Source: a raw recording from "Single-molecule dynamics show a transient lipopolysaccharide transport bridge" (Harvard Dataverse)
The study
The authors image single dye-labelled subunits (LptA, B, C, D or E) of the machine that carries lipopolysaccharide from the inner to the outer membrane of bacteria (inferred to be live Escherichia coli). Fast recordings serve tracking; slower ones serve spot lifetimes.

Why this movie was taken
It is one of many lifetime recordings in the collection, not chosen for what it shows. Cells are untreated, with no stimulus during the movie. Grey is LptC, the inner-membrane-anchored subunit; tag and exact dye are unknown. TIRF lights only the side of each cell next to the coverslip. Single panel, no cell outlines. 150 frames, 500 ms exposure with dark gaps, 1.22 s apart on average but uneven (longer gaps after frames 68, 81, 88 and 104), covering 0 to 181.3 s of a 240 s recording. A spot-rich 30.7 µm crop, 0.080 µm per pixel, smoothed, static background subtracted, fixed contrast; no bleach or drift correction. Brightest objects saturate. Spots may vanish by bleaching, blinking or leaving the lit zone; some may be dye on the glass.

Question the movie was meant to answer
How long do individual LptC spots stay visible in untreated cells, and do they stay in place or move?

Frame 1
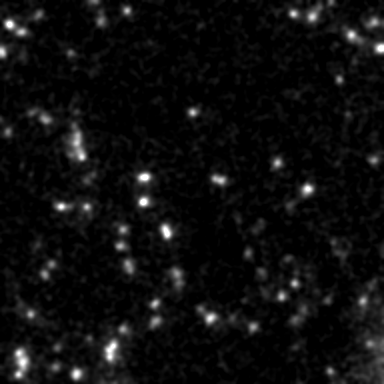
LptC is one part of the machine that carries lipopolysaccharide out to the bacterial surface. From other work, two LptB ATPases power LptF and LptG, which lift lipopolysaccharide from the inner membrane; LptC, held there by a single helix, passes it to LptA, whose jellyroll folds form a bridge across the periplasm to LptD and LptE in the outer membrane. ATP-driven loading pushes the lipid along this bridge.

Joining the bridge should tether LptC to the nearly immobile LptDE, whereas unbridged LptC should wander in the fluid inner membrane. The recording therefore asks how long LptC stays in one place, in untreated cells that are presumably still exporting lipopolysaccharide.

At the start, many labelled LptC molecules appear slow enough to give compact spots during a 500 ms exposure, as fast diffusion would smear them. Some lie alone, while others form pairs or short rows up to about 3 µm long, plausibly several molecules along one unseen cell. Fainter, broader patches may be mobile LptC or molecules deeper in the lit zone. The brightest spots could hold more than one dye, and isolated ones could be dye on glass. One frame cannot show persistence or prove bridging.

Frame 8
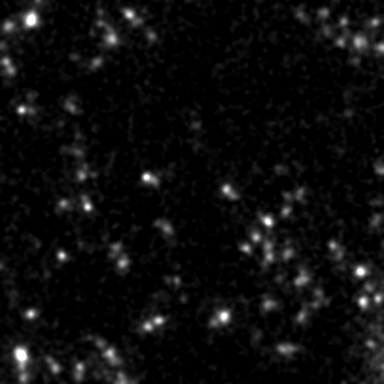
Most labelled LptC is not staying put: over these 9 s most spots last only one or two frames before the pattern is redrawn, so few 0 s spots can be matched to a spot now. Yet fresh spots keep arising in the same few-micrometre neighbourhoods while the gaps between them stay dark. That fits LptC wandering within the inner membrane of individual unseen cells, probably pausing or slowing enough to look compact for 500 ms. The 0 s compactness therefore says little about bridging.

A minority persists. The upper member of the central pair holds its site throughout; its partner site becomes less steady, with another spot appearing between them at 2 s and little left there by 7 s. A lone spot near the lower left also stays fixed while brightening and dimming. These could be LptC held by LptA–LptDE bridges, but dye on glass would also stay fixed. At 1.2 s spacing, departure, blinking and replacement by another LptC cannot be separated.

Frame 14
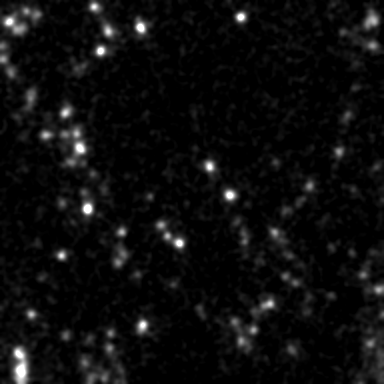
LptC keeps splitting into two behaviours, and the held fraction now shows a spread of dwell times. Most molecules still redraw within one or two frames, as expected for LptC wandering in the inner membrane. Two sites on the left, however, stay lit in every frame without visible displacement; one dims and then brightens at 16 s. The upper member of the pair left of centre, fixed since 0 s, is gone from its place by 15 s, a stay of about 14 s. A spot near the left edge holds until 12 s and is gone by 13 s, whereas a new one settles left of centre at about 12–13 s and remains within a few hundred nanometres.

Such arrivals and losses would fit LptC joining and leaving LptA–LptDE bridges, but bleaching or blinking could also end a spot. The spot nearest the centre, which is not one of that pair, drifts up to about 1 µm and returns, so it is probably slow or exchanging LptC rather than one rigid anchor. One spot arises in formerly dark space at 15–16 s, either LptC in a sparsely labelled cell or dye landing on glass.

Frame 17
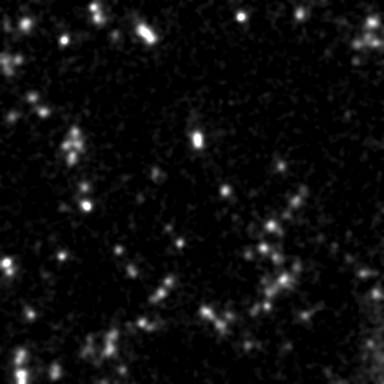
LptC keeps its division between roaming and held molecules, and this interval shows how the two can sit side by side. In a row of three spots just left of centre, one LptC site stays fixed through all four frames, though dimmer after 16 s, while the middle one is lost by 17 s and the outer one fades by 19 s. If all three share a cell, cell movement cannot explain the difference; local tethering, perhaps to LptA–LptDE, could.

The central site favours exchange or escape over a rigid anchor: its spot is present at 17 s, missing at 18 s, and replaced at 19 s by one about 0.5 µm away. By contrast, a site below and left of centre darkens at 17 s but is lit again in nearly the same place at 18 s. That could be a blink or a second LptC binding there, so counting every gap as departure would shorten the apparent dwell.

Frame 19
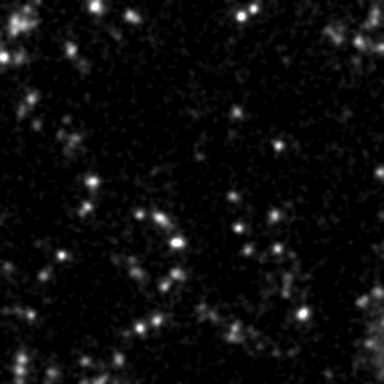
The row just left of centre now shows LptC being resupplied around a held site. At 21 s only the fixed LptC remains lit there; by 22 s that site has brightened and widened, and two further spots have appeared along the row, one elongated. The most likely reading is that roaming LptC from the same inner membrane has come in, with a second molecule beside the held one. A single anchored molecule simply recovering from a blink would not explain the widening. This supports a shared cell but does not show new bridges forming.

LptC at the central site moves about 0.6 µm by 21 s, then dims but stays within 0.3 µm at 22 s, again slow motion or exchange rather than a rigid anchor. A brighter spot above it shifts about 1 µm by 21 s and is lost by 22 s. Next to the central site, a spot appears at 21 s and keeps its place at 22 s, so arrest and slow movement occur side by side. Several left-hand sites stay put. LptA–LptDE tethering could hold them, although two frames cannot establish a dwell time for the new arrival.

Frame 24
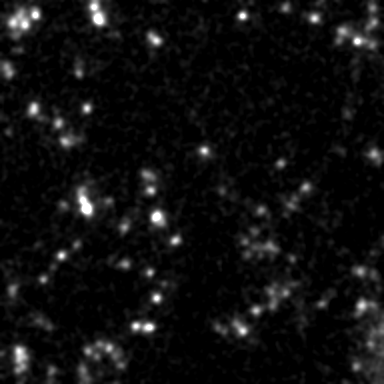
LptC's held molecule in the row just left of centre reaches the end of its stay. Its site shrinks back to a small, dimmer spot in the old place at 23 s as the companions fade, which supports the earlier reading that a second LptC had only passed through. It is dimmer still and displaced at 24 s and dark at 26 s, after holding for about 10 s. The spot that lights at 27 and 28 s lies about 0.4 µm from the old site, far beyond the few tens of nanometres by which the held spot had varied. Another LptC, or the same one released and slowed nearby, therefore fits better than a blink of one tethered molecule. Next along the row, a second site lights at 22, 24, 27 and 28 s with gaps between, as if roaming LptC revisits it.

Right of centre, compact spots give way to shifting groups of dimmer ones, and below centre about 6 µm of aligned spots appears at 23 s. These probably trace mobile LptC along the membranes of unseen cells, perhaps two end to end. Meanwhile one left-hand site stays fixed in every frame; stuck dye remains possible there.

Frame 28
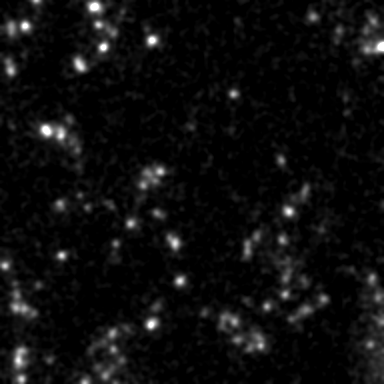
LptC keeps separating into held and roaming molecules, and a neighbouring pair left of the central row shows two very different stays ending separately. The lower member has been lit in the same place since the recording began; the upper one lies about 0.8–1.1 µm from it through 30 s and shifts slightly. By 32 s the upper one has gone, while the lower remains in place before fading to a faint trace at 33 s, a stay of over 30 s. A brief visitor beside a molecule held by LptA–LptDE would look like this, though the long stay could also end by dye bleaching. An isolated site below the pair stays lit and fixed in all five frames, a long dwell or stuck dye.

In the central row, one LptC site dims but shifts no more than a few hundred nanometres; its neighbour nearly vanishes at 30 s and relights close by at 32 s, leaving slow motion or exchange open. Roaming continues around them: a very bright spot above the row appears only at 29 s, and by 33 s several dim spots cluster there, probably LptC newly wandering through the same membrane.

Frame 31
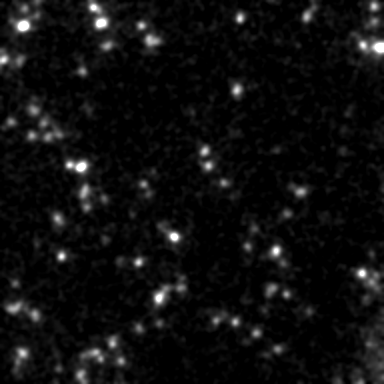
LptC again combines brief visits with longer stays, and one arrival can be timed from its start. Below the central row, a molecule appears at 34 s where only faint signal lay at 33 s, then stays within about 0.3 µm through 37 s. It wanders several times more than the rigidly fixed sites do, and the same place had been lit at 27–29 s. Slowed LptC, or repeated visits to one place, therefore fits as well as capture by LptA–LptDE. Above and left of the row, two adjacent LptC spots appear at 35 s and are still there, brighter, at 37 s; capture or a brief pause would both look like this.

In the row, the left-hand LptC site holds through 35 s, brightens, and is gone at 37 s. Its neighbour disappears as a bright spot lights about 1.6 µm away, which could be one molecule escaping or two unrelated ones. The isolated left-hand site stays fixed.

In the sparse area above and right of centre, one LptC spot goes dark at 35 s and relights at 37 s displaced by several hundred nanometres, which suits slow motion or replacement better than dye rigidly stuck to glass.

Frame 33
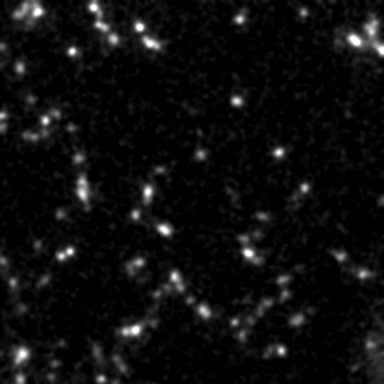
LptC held and LptC roaming are both visible again, and one short stay now has a beginning and an end. The molecule that appeared below the central row at 34 s is gone from its place at 38 s, a loose stay of about 3–4 s rather than a rigid hold. A bright spot lies some 2 µm away, which could be the same LptC or another; bleaching would also end the stay.

The isolated left-hand site does not move, but a second LptC appears about 0.8 µm from it at 38 s and is still there at 39 s. That makes a held molecule in a cell somewhat likelier than stuck dye, without excluding it.

In the sparse area, LptC creeps about 0.9 µm in one direction over two steps while other spots stay fixed, so stage drift is not the cause. This supports the earlier slow-motion reading. Below and right of centre, dim LptC spots line up over about 5 µm, probably along an unseen cell.

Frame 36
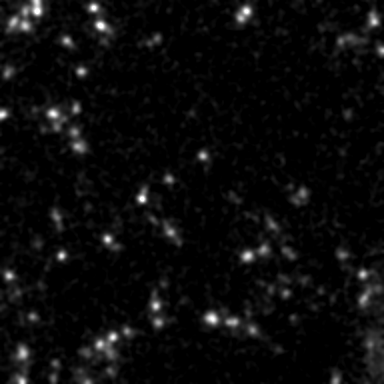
Labelled LptC molecules are mostly roaming, and the clearest new sign is smearing along what are probably cell axes. In the central row, a compact LptC signal shifts by less than about 1 µm through 41 s, then becomes a dim streak roughly 2 µm long at 43 s, as if a slowed molecule had sped up within one exposure. Two overlapping molecules could look similar.

The isolated left-hand LptC site stays fixed in all four frames, while its companion from 38 s fades by 41 s. At 41 s, faint streaks run about 3 µm through that site, which favours a held molecule in a cell over stuck dye. In the sparse area, one LptC site also holds throughout, whereas two others are lost from their places by 40 s.

Below the central row, one LptC stays put at 40–41 s and is lost by 43 s, while a neighbour holds from 41 to 43 s. LptA–LptDE tethering could explain these stays, but bleaching could end them.

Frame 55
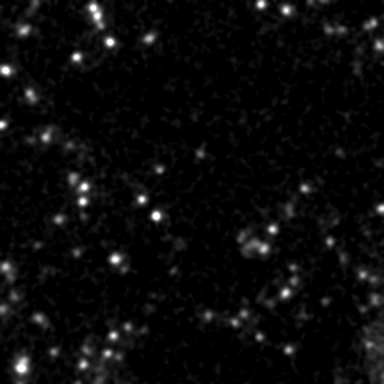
LptC's held fraction now includes dwells of more than 20 s. In the central row, one LptC site is lit at nearly the same position in every frame, as are another right of centre from 45 s and one near the right edge. That rules out stage drift, and because none of the three goes dark even once, blinking or exchange would have to be faster than one frame. Tethering to LptA–LptDE fits, though stuck dye remains possible.

Beyond the held row site, two very bright LptC spots at 46 s are gone from their places by 50 s, perhaps several roaming molecules that paused together. Another site there lights at 54 s, stays in place to about 65 s and is dark at 66 s, an intermediate stay of roughly 11 s.

The isolated left-hand site lasts to about 55 s, then drops within one frame and stays dark to 66 s, after about 40 s in place. Release or bleaching would fit better than a brief blink, but the loss does not exclude stuck dye. Right of centre at 66 s, LptC makes a curved smear about 2 µm long, probably molecules moving along a cell's membrane during the exposure.

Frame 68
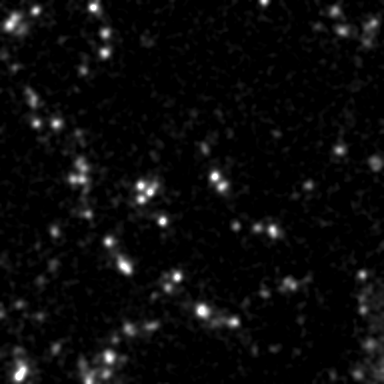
LptC molecules that hold and molecules that roam now sit side by side most clearly to the right of centre. One LptC site there is lit in the same place in every frame, a stay now of about 37 s. Around it the pattern is redrawn each time, from the curved smear at 66 s through scattered spots at 68 s to a streaky patch at 79 s. LptA–LptDE tethering of one molecule among mobile ones, in the same or an adjacent cell, would explain this.

The central row's fixed LptC also stays throughout, while companions come and go within about 1–1.5 µm, suggesting visitors; at 82 s two spots sit beside it, too new to tell a visit from a hold. Its farther neighbour is dark at 68 and 77 s and reappears about 0.5 µm away at 82 s, which favours replacement or slow motion.

The right-edge site is still lit in place in every frame, now for nearly 50 s, so it is among the longest stays yet; a bridge or stuck dye would both explain it. A new hold starts above and right of the row by 75–77 s and persists at 82 s.

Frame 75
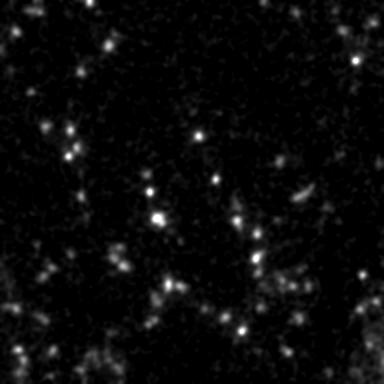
LptC can be held at two sites side by side in the central row. Two LptC signals there, about 0.9 µm apart, keep their places from 82 to 89 s; by 90 s one is gone and the other remains. The one lost had been lit in the same place in every frame since 41 s, a stay of about 48 s. Two separate LptA–LptDE bridges would suit such stays better than passing pauses, though release and bleaching look alike.

Just beyond them, LptC flares at 83 s, shifts and fades, then flares again at 90 s, probably several roaming molecules overlapping. These flares follow a rod set at a different angle, probably the next cell, so the lost neighbour is unlikely to have joined them.

Far to the right, LptC lingers within roughly 0.7 µm until 89 s, then forms a streak up to about 2 µm long at 90 s, as if a slowed molecule sped up or several overlapped. Lower near the right edge, the long-held site never shifts in any frame, arguing against stage drift; stuck dye remains possible.

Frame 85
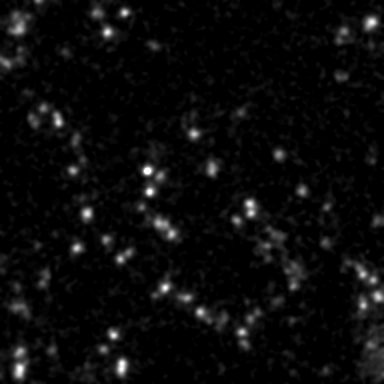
LptC in the central row shows a succession of separate holds rather than one long one. The site lit in the same place in all seven frames is the newer of the pair seen at 82–89 s, so its stay so far is about 21 s; its older neighbour has already gone. About 1.7 µm from it, a further LptC lights at 97 s and keeps its place to 102 s. LptA–LptDE tethering of different molecules at different sites would explain this, and dye stuck to glass would be a less natural reason for fixed spots to keep starting in a region where roaming LptC is also seen.

Two other fixed LptC sites, one up and right of the row and one near the upper right corner, last through 96 s and are gone by 99 s. Since their fixed neighbours survive, a focus change is unlikely, leaving release or bleaching.

In what is probably the next cell of the row, the flaring site dims at 92 s, brightens at 94–96 s and dims again within a few hundred nanometres, so repeated visits to one place fit as well as chance overlap. To the lower right, LptC gathers brightly at 96–100 s, then becomes a diffuse patch, probably still roaming.

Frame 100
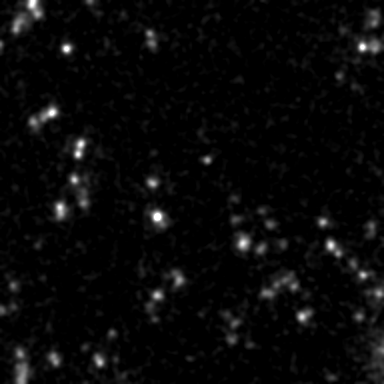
Two LptC holds in the central row end here after similar stays. The site lit since 97 s stays fixed to 118 s and is lost by 119–120 s, a stay of about 21 s. A second LptC was already about 1 µm away at 118 s, while the fixed one was still lit, so the dimmer spot near there at 120 s need not be the fixed molecule set free. Its neighbour 1.7 µm away, lit since about 81 s, is last seen at 106 s, after about 25 s. Release from LptA–LptDE bridges or bleaching could end either.

Another hold starts farther along, probably in the next cell: a bright LptC appears at 110 s, about 3.8 µm from the first site, and keeps its place to 120 s. Because it does not shift, stage drift cannot explain its neighbours' losses.

Near the lower right, a fixed spot lit evenly since 0 s disappears in a single step at about 118 s. Almost nothing else ever lit close to it, so it is probably one dye on glass, and it shows that a dye can survive about two minutes here.

Elsewhere LptC keeps roaming. Spots aligned over nearly 9 µm on the left at 105 s, probably along more than one cell, have mostly dispersed by 108 s, yet the same area refills by 120 s.

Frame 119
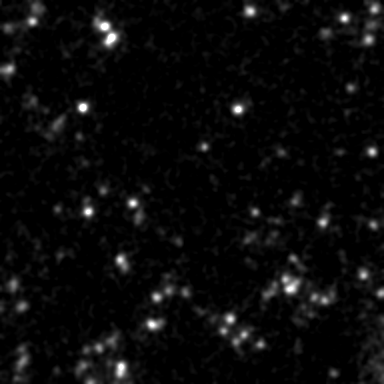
LptC shows its widest contrast in dwell time yet. Right of centre and near the right edge, two sites stay in place in every frame while the membranes between and beside them are redrawn. The right-edge site has now been lit without a dark frame since 34 s, about 110 s, among other active LptC, so LptA–LptDE tethering could explain it. The right-of-centre site is different: almost no other LptC has lit within about 1 µm of it so far, so it is probably dye stuck outside any labelled cell.

In the central row, the bright LptC that settled by 110–112 s holds through 124 s, after roughly 14 s. At 128 s a dimmer spot lies about 0.8 µm away, either the same molecule freed or a visitor after bleaching. By 129–131 s another hold has begun about 2.3 µm off, probably in the neighbouring cell, and it keeps its place to 144 s. Below it a further site lights by 125 s and also stays.

Below and right of centre, LptC keeps refilling the same patches, diffuse at 136 s and compact by 144 s. So late in the recording, roaming LptC probably still arrives from unlit parts of each cell, replacing molecules that bleach.

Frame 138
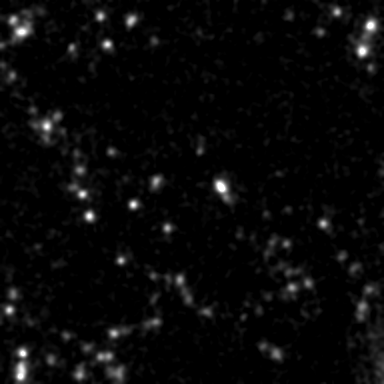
LptC's longest unbroken stay ends here while other holds continue. The right-edge site, lit in place since 34 s, fades at about 150–154 s, after some 117 s; another fixed LptC nearby lasts through 159 s and is gone by 163 s. Release from LptA–LptDE or bleaching could end either, and only stuck dye or a very stable bridge would last as long as the first. Right of centre, the isolated site held since before 120 s is still lit, still with almost no LptC around it, as expected for dye on glass.

Left of centre, two sites some 4.6 µm apart stay fixed in all seven frames; the upper is the hold that began at about 129–131 s and the lower dates from about 125 s. The lower dims, and gains close neighbours at 144 s and again at 159–163 s, yet its position does not shift, as expected if mobile LptC passes a molecule tethered to LptA–LptDE. Stuck dye or replacement remains possible.

Between and to the right of these two, LptC spots from 156 to 167 s move back and forth by about 0.5 µm per sample, suggesting slow motion or exchange. Another site, left of both, shifts until 156 s and then stays put from 159 s, perhaps newly captured.

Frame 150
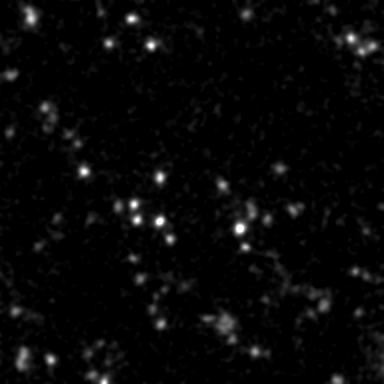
LptC ends the recording still divided into a few held molecules and many roaming ones. Left of centre, the upper LptC hold stays lit and fixed in all seven frames, now about 52 s without a dark frame; another site near the top left stays within a few hundred nanometres, arguing against large stage drift. The lower hold lasts to about 174 s, roughly 50 s in all, and then loses its place through release from LptA–LptDE or bleaching. The isolated site right of centre is dark from 172 s, most simply a dye on glass bleaching, since almost no LptC was ever seen around it.

Just right of the upper hold, roaming LptC refills one narrow lane: a pair at 169 s, a 2 µm streak at 172 s, one spot at 176 and 179 s, a pair at 181 s. This is probably one cell's membrane. Farther right, LptC lingers within about 0.7 µm from 172 s, suggesting slow motion or exchange.

Untreated LptC therefore shows both behaviours, but true bridge lifetimes would need bleaching and stuck-dye controls.

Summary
LptC is the inner-membrane link in the lipopolysaccharide exporter. From other work, LptB2FG uses ATP to extract lipopolysaccharide, and LptC passes it to an LptA bridge ending at LptDE [PMC12498426]. Outer-membrane proteins have restricted mobility, and another envelope bridge is known to impose it on an inner-membrane protein [PMC5852019]. Bridged LptC should therefore stay put, while unbridged LptC should wander.

Both behaviours ran throughout. About three quarters of spots had no match in the same place in the next frame, and most reappeared within the same few-micrometre neighbourhoods. Smears about 2 µm long at 43, 66, 90 and 172 s fit faster movement. A minority held fixed sites: about 11 s (54–65 s) and 14 s (110–124 s) in one central-row cell. Just above it, separate sites were held at about 0–14, 41–89, 81–106, 97–118 and 129–181 s. One right-edge site stayed lit from 34 to about 151 s. Holds ended while fixed neighbours survived. Visible spots fell by about a quarter to a third, so roaming LptC kept replacing much of what bleached or left.

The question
The movie answers this partly. LptC does both: most spots disappear or shift within one or two frames, while a minority stay in place from about 10 s to nearly two minutes. The redrawing is clearest at 0–9 s; the holds are clearest at 41–118 and 129–181 s. Stage drift was only about 0.1 µm.

It does not give a bridge lifetime. Bleaching, release and replacement look alike, and some holds were cut off by the recording's end. Stuck dye is a real contributor: about a fifth of the longest stays had almost no other LptC near them, including one lit from 0 to 118 s and one right of centre from 116 to 171 s. In a companion recording with cell outlines, roughly half of the spots fixed for over 12 s lay off the cells. The whole movie added together draws rod-shaped cells, which supports assigning most spots to cells but cannot replace true outlines.

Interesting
1. In the rod-shaped area left of centre, LptC holds followed one another at sites from about 0.5 to several micrometres apart, sometimes overlapping in time. It could be a few LptA–LptDE partners taking up LptC in turn, or chance. Confidence is high for the separate holds, low for the cause. Two-colour imaging of LptC with LptD, asking whether each hold starts on an LptD spot, would test it.

2. Some LptC is neither fixed nor freely roaming, staying within about 0.3–1 µm for several frames (34–37, 156–167 and 172–181 s). One central-row spot also reappeared 0.4 µm from a lost hold at 27 s, not in its place. It might be in LptB2FG without a complete bridge, or several molecules might be exchanging. Confidence is moderate for the motion, low for the cause. Fast tracking with LptA depleted, or with an LptC mutant unable to bind LptA, would help.

3. A neighbourhood near the lower left corner is bright throughout. Added over time it is a rod about 3 µm long and 1 µm wide, filled with changing spots, and it dims by about 40%, so a heavily labelled cell is likelier than debris. Confidence is moderate. Cell outlines and unlabelled-strain controls would distinguish these.

